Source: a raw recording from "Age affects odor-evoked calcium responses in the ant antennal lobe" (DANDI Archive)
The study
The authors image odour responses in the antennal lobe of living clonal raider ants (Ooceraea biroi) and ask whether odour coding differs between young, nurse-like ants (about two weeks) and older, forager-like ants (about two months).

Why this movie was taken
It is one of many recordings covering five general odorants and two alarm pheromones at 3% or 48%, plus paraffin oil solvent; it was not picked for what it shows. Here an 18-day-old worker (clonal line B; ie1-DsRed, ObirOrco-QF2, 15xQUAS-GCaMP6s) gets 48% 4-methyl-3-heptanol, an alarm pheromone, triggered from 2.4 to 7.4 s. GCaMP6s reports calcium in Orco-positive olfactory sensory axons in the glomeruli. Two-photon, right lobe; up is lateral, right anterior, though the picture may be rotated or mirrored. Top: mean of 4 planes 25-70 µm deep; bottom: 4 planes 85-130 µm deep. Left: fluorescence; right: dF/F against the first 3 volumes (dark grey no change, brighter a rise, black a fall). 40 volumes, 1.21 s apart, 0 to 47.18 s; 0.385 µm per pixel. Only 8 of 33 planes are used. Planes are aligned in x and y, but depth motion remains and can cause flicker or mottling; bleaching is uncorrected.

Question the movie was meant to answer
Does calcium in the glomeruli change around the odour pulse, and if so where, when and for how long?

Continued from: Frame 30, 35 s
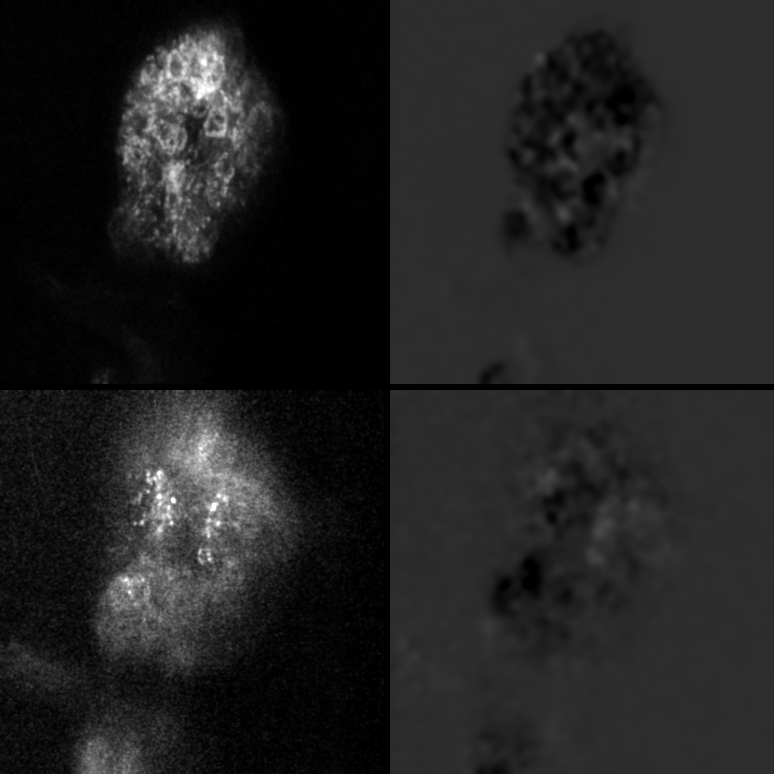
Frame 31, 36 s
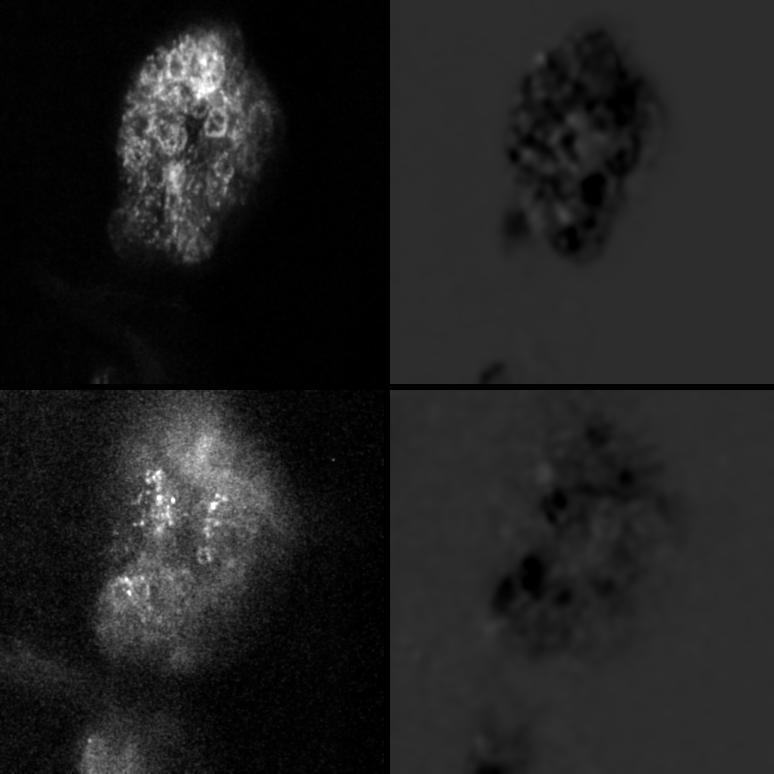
The deep lobe slips out of its 35 s position within one volume, taking the anterior axons' apparent rise with it. That rise fades to a trace, while the row of puncta and its small ring dim, the same appearance and collapse as at 10 to 11 s and 19 to 21 s. A third cycle, nearly 29 s after the odour command ended, makes it hard to read the earlier anterior rises as calcium driven by 4-methyl-3-heptanol.

Falls deepen around the upper deep puncta and appear as new dark spots farther lateral, yet a small compact rise remains right beside that upper group. Such pairing suggests terminals displaced from their baseline positions rather than inhibited. Shallow glomeruli keep their outlines but darken somewhat more evenly; bleaching may contribute to the lasting deficit, but not to so quick a change in pattern. The medial candidate glomerulus shows no clear renewed rise.

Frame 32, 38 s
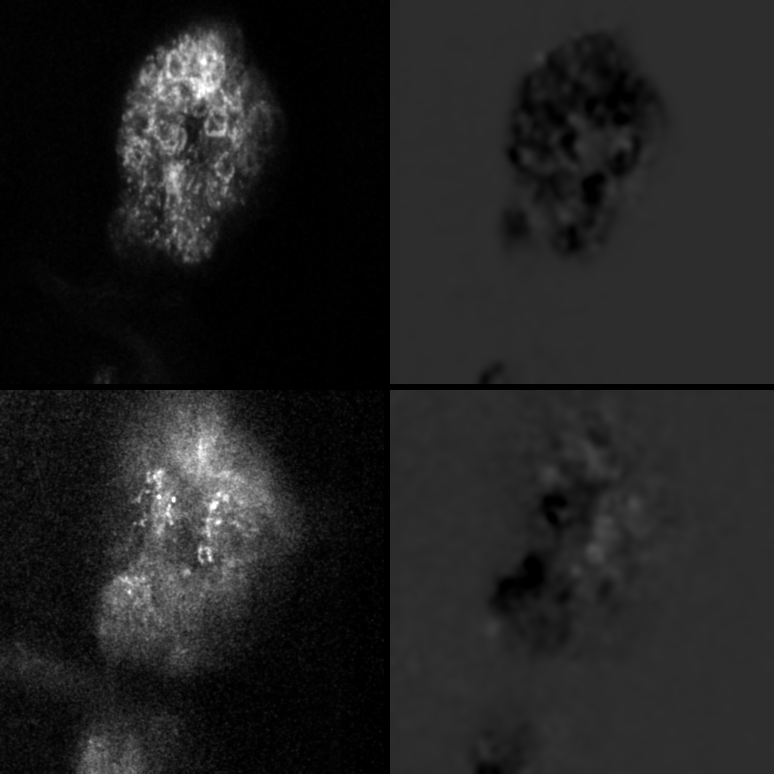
The deep lobe swings back toward its 35 s position, and the anterior axons' apparent GCaMP6s rise returns with it, about 30 s after the odour command ended. The puncta there sharpen again into a row ending in a small ring, and a new patchy rise appears farther lateral where dark spots lay one volume ago. Meanwhile, the falls around the lower deep puncta merge and those around the upper group persist, so neighbouring axons again change in opposite directions, as expected if tissue is tilting or sliding through the planes.

Shallow falls become more even laterally, as at 19 s, but the bright lateral rim seen then does not return, so the lobe is not retracing exactly the same movement. The rise has now recurred at uneven intervals unrelated to the pulse; one volume every 1.21 s is too slow to tell whether a faster rhythm, such as haemolymph pumping, underlies it. The medial candidate glomerulus shows no clear renewed rise.

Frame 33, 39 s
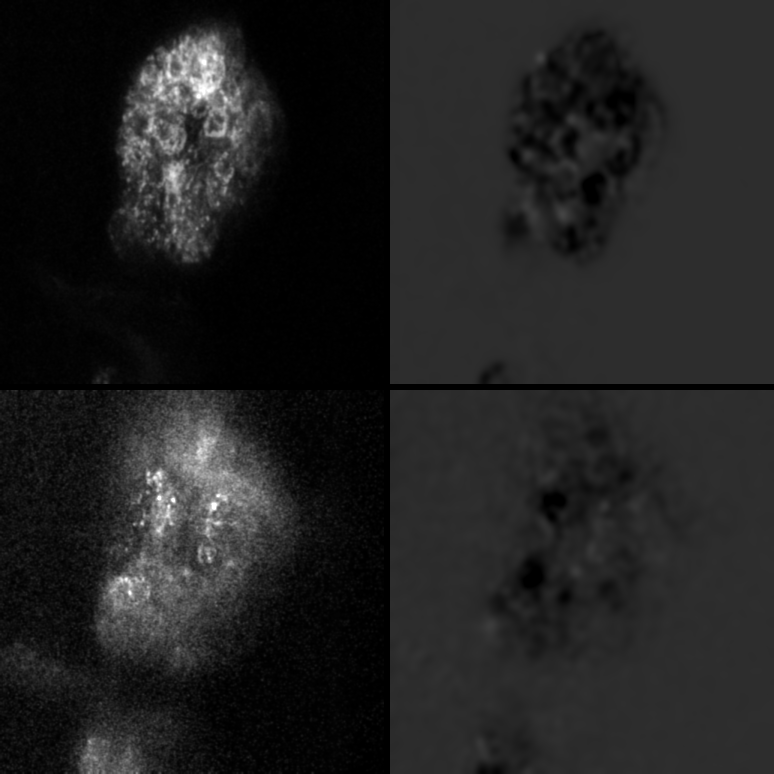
The deep lobe slips out of its 38 s position within one volume, and the anterior axons' apparent GCaMP6s rise again collapses to a trace, about 31 s after the odour command ended. This fourth appearance and collapse strengthens the case for tissue movement. The patchy rise farther lateral also goes, with small dark spots in its place. The merged fall around the lower deep puncta shrinks to a compact core as those puncta sharpen into a clearer glomerular outline, so those axons were out of focus rather than silenced.

Compact falls in both deep puncta groups survive this swing. Lasting displacement probably explains them, perhaps with some bleaching; a long drop in terminal calcium is possible, but bright puncta beside the upper fall favour displacement. Shallow glomeruli change little beyond slightly patchier falls and small medial rises. The medial candidate shows no renewed rise, and no other glomerulus convincingly responds to 4-methyl-3-heptanol.

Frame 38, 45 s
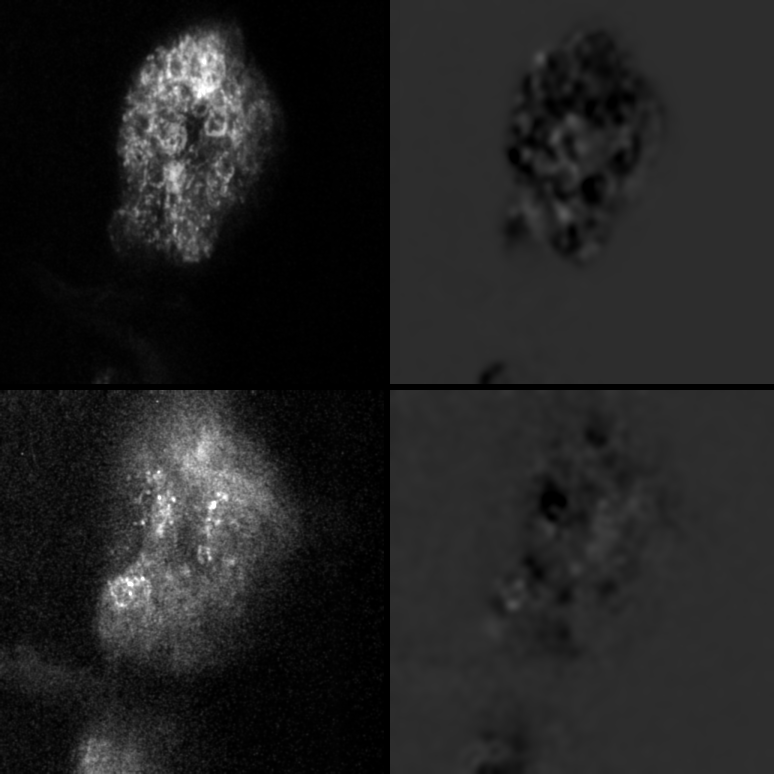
One deep glomerulus, formed by the lower group of axon puncta, drifts back into the imaged planes, showing that its long dimming was mostly displacement. At 40 s its outline blurs and the fall there spreads as the anterior rise briefly returns, the familiar swing again. From 41 to 45 s the glomerulus steadily sharpens into a complete ring of puncta, while the fall shrinks to a remnant and a small ring-shaped rise appears.

Because sensory terminals probably concentrate in the outer shell, calcium entry could also trace a ring. But this one emerges with the sharpening outline, some 37 s after the odour command ended, so refocusing is likelier than a late response to 4-methyl-3-heptanol. Bleaching, which I allowed at 39 s, cannot be the main cause of a fall that reverses.

The upper group's fall persists, fitting tilt rather than uniform return. Shallow glomeruli regain only slight central rises, and the medial candidate stays without a clear rise.

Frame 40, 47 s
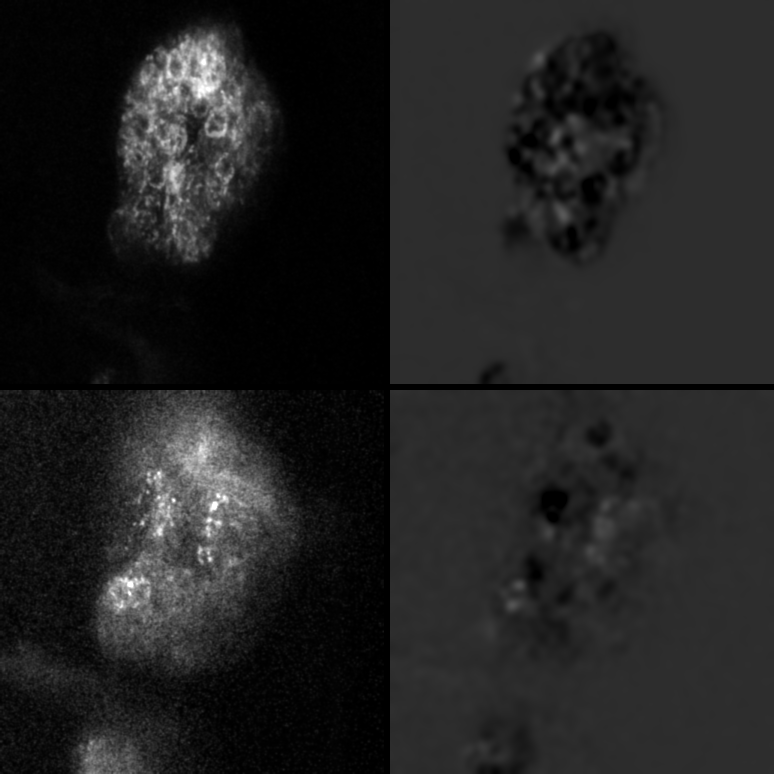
The lobe is still moving at the end of the recording, and its sensory axons show no convincing new calcium response. The apparent rise in the deep anterior axons returns, weak at 46 s and clearer at 47 s, as their puncta sharpen again into a row ending in a small ring. Some 40 s after the odour command ended, this is hard to link to the pulse. The lower glomerulus meanwhile changes from an open ring to one with bright puncta inside, and its ring-shaped rise breaks into a few spots. A slice sliding from the middle of a terminal-rich shell toward its cap could look like this, which fits refocusing better than a late response. The upper group's fall persists, while shallow central rises and surrounding falls both strengthen slightly.

Overall, the medial focus is the one probable glomerular response to 4-methyl-3-heptanol: it rose at 8 s, plateaued until about 19 s and declined to baseline by about 33 s, whatever the surrounding tissue was doing. It has since stayed at or below baseline, as has the tissue around it, so it has not rebounded. One trial cannot prove that the odour caused it. Responding glomeruli could also lie in the unshown planes.

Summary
Olfactory sensory axons carry odour signals from the antenna into antennal lobe glomeruli, where GCaMP6s reports calcium in these Orco-positive inputs, not in the lobe's output neurons. At 0 s the lobe was at rest, with many shallow glomeruli outlined by bright axon rims. The alarm pheromone 4-methyl-3-heptanol was commanded from 2.4 to 7.4 s. One compact glomerulus-like site, about 10 µm across at the nominally medial end of the deep lobe, rose to about 50% over baseline at 8 s, held a plateau of about 70 to 84% from 10 to 19 s, then declined gradually to baseline by about 33 s. A much dimmer patch farther medially, beyond the lobe's edge, rose and declined in step; it may be a second responding structure or scattered light.

Most other changes are better explained by the lobe moving through the imaged planes. Deep anterior axons appeared to brighten, then collapsed within one volume, at 10, 19, 35, 38 and 40 s, and brightened again at 47 s, as their puncta sharpened. An abrupt whole-lobe shift at 34 s largely reversed at 35 s. The lower deep glomerulus dimmed for long periods, then refocused from 41 to 45 s. Shallow falls probably mix displacement with some bleaching.

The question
Probably yes, at one place. A deep medial glomerulus rose some 5 to 6 s after the trigger, stayed above half its maximum until about 25 s, roughly 17 s in all, and was back at baseline by about 33 s. Movement is a poor explanation: the glomerulus was already faintly outlined there at rest, it ignored the anterior swings at 10 to 11 and 19 to 21 s, and the shallow lobe held a similar arrangement at 6 to 7 s and 31 to 33 s without it. In another young worker given the same odour, compact rises also began at about 7 to 10 s, so the delay may lie in odour delivery; lingering odour or prolonged firing could explain the duration. Motion still adds error to its size and timing, and one trial without a solvent control cannot prove that the odour caused it. No shallow glomerulus responded convincingly, and the frames at 36 and 47 s show anterior changes unrelated to the pulse. Sparse activation fits this movie but is not proven; 25 of the 33 planes are not shown, and motion could hide weak responses.

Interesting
1. Sensory axons form bright rims around darker cores in many shallow glomeruli (0 s), and a deep glomerulus appears as a ring at 45 s. Input synapses may concentrate in an outer shell, with other neurites filling the core. I am fairly confident of the axon pattern, not of the synapses. Co-staining axons, projection neurons and synaptic proteins would test this.

2. Some deep axons carry coarse, bright puncta, unlike the diffuse glow around them. These could be large boutons, axon bundles or accumulated indicator. The pattern is clear, its cause uncertain, since scattering blurs deep tissue. A membrane label and electron microscopy could distinguish them.

3. The lobe returns repeatedly to similar positions at uneven intervals, with one abrupt excursion at 34 s. Muscle or haemolymph pumping may move the brain. Movement is highly likely; its source, and any link to pheromone-evoked behaviour, is a guess. Faster imaging of a calcium-independent reference in the same axons with body video, during pheromone and solvent trials, would test this.

